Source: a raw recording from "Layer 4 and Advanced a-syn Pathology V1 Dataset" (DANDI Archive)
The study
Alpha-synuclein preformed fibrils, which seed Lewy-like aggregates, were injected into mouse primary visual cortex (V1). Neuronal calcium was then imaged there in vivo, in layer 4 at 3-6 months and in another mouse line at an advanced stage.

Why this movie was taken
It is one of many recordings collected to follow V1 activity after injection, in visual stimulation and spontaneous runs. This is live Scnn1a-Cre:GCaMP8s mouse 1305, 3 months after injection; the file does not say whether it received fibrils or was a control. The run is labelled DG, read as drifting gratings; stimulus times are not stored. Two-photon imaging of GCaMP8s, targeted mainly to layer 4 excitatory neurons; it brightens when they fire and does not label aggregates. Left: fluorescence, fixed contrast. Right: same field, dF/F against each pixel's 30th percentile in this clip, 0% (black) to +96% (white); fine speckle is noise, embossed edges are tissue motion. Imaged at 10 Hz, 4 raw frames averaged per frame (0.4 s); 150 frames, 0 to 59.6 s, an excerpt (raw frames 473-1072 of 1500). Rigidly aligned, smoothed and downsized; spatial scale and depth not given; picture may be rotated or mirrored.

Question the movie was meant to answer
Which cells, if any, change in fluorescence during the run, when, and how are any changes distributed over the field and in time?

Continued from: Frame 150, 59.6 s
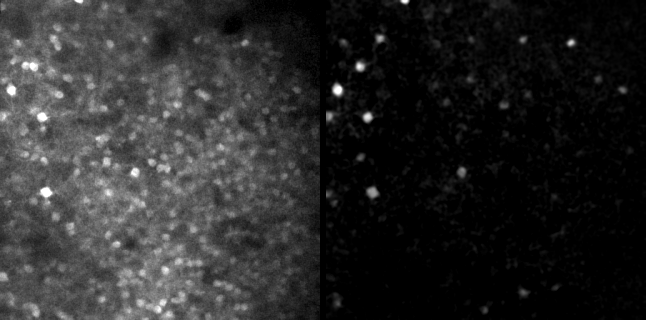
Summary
Layer 4 excitatory neurons of V1 combine thalamic drive with recurrent input from neighbours. Spiking admits calcium, which GCaMP8s reports as a brightening. Over 59.6 s a sparse, scattered ensemble kept changing its membership, and most visible somata stayed near baseline at any moment.

About a dozen neurons stood out at 0.0 s and were gradually replaced. From 18.0 to 19.2 s about a dozen neurons rose close together, and about half of the ensemble of 18 to 29 s had also been active before 13 s. A lower-middle neuron was intense from about 19.2 to 29 s. Between 28.8 and 30.4 s almost the whole active set was exchanged: of 11 neurons active just before, 3 remained active just after. Activity then showed mainly in the upper left (30.8 s), and two right-of-centre neurons came on together at 33.2 s, the upper one lasting about 8 s. A lower-left neuron was intense from 42.4 to about 53 s. By 59.6 s, firing was concentrated in a few left-sided neurons.

GCaMP8s decays fast (median half-decay about 0.14 s after gratings in V1 layer 2/3, PMC10060165), so episodes lasting seconds probably reflect continued spiking. The diffuse background also swung repeatedly, often with signs of tissue motion, so it is not a reliable measure of network activity.

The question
The movie answers this partly. Individual neurons clearly change: isolated somata rise far above their surroundings in episodes from under 1 s to more than 10 s. Strong examples are the lower-middle neuron (22.0 s), the left neuron (30.8 s), the lower-left neuron (45.2 s) and the left-edge neuron (59.6 s). Active cells are scattered, with more on the left at 30.8 and 59.6 s. Many onsets are staggered and there is no network-wide burst, but membership also switches in steps, most sharply near 30 s and less so near 18, 33, 42 and 53 to 54 s.

Weak cells, exact counts and neuropil changes remain uncertain because focus probably shifts, as the embossed texture at 30.8 s suggests. The resting anatomy is nearly unchanged across 30 s, so focus alone is unlikely to explain that switch. Without stimulus times, treatment or aggregate labelling, grating responses and any alpha-synuclein effect cannot be judged.

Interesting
1. The ensemble near 30 s is exchanged within about 1.5 s, and weaker switches lie roughly 12 s apart (18, 30, 42, 53 to 54 s), with another at 33.2 s. Another grating run of this mouse, 3 months after injection, also switches sharply (26.0, 39.6, 46.0 s) but not at that spacing; its spontaneous run at 6 months changes more gradually. A new stimulus, movement or arousal could each do this, and motion accompanies several switches. I am fairly sure of the 30 s switch, not of its cause or the spacing. Align all 1500 raw frames to stimulus and locomotion records.

2. About a dozen neurons stay active for roughly 10 s or more, including the lower-middle, lower-left and an upper-row neuron, while most episodes last 1 to 3 s. This could mean prolonged drive, strong recurrent support or abnormal excitability. Confidence in the durations is moderate, and low in any cause. Compare fibril and control mice, and check these cells for aggregates afterwards.

3. The adjacent pair left of the second bright-at-rest soma is clearly active together only near 22.0 s. The left member fires alone at 9.6 s and the right one alone at 37.2 s and for most of 41 to 47 s, so across the clip their signals are weakly anticorrelated. They probably share little drive; confidence is moderate. Measure motion-corrected tuning and trial-by-trial correlations, then test connectivity by paired recording.

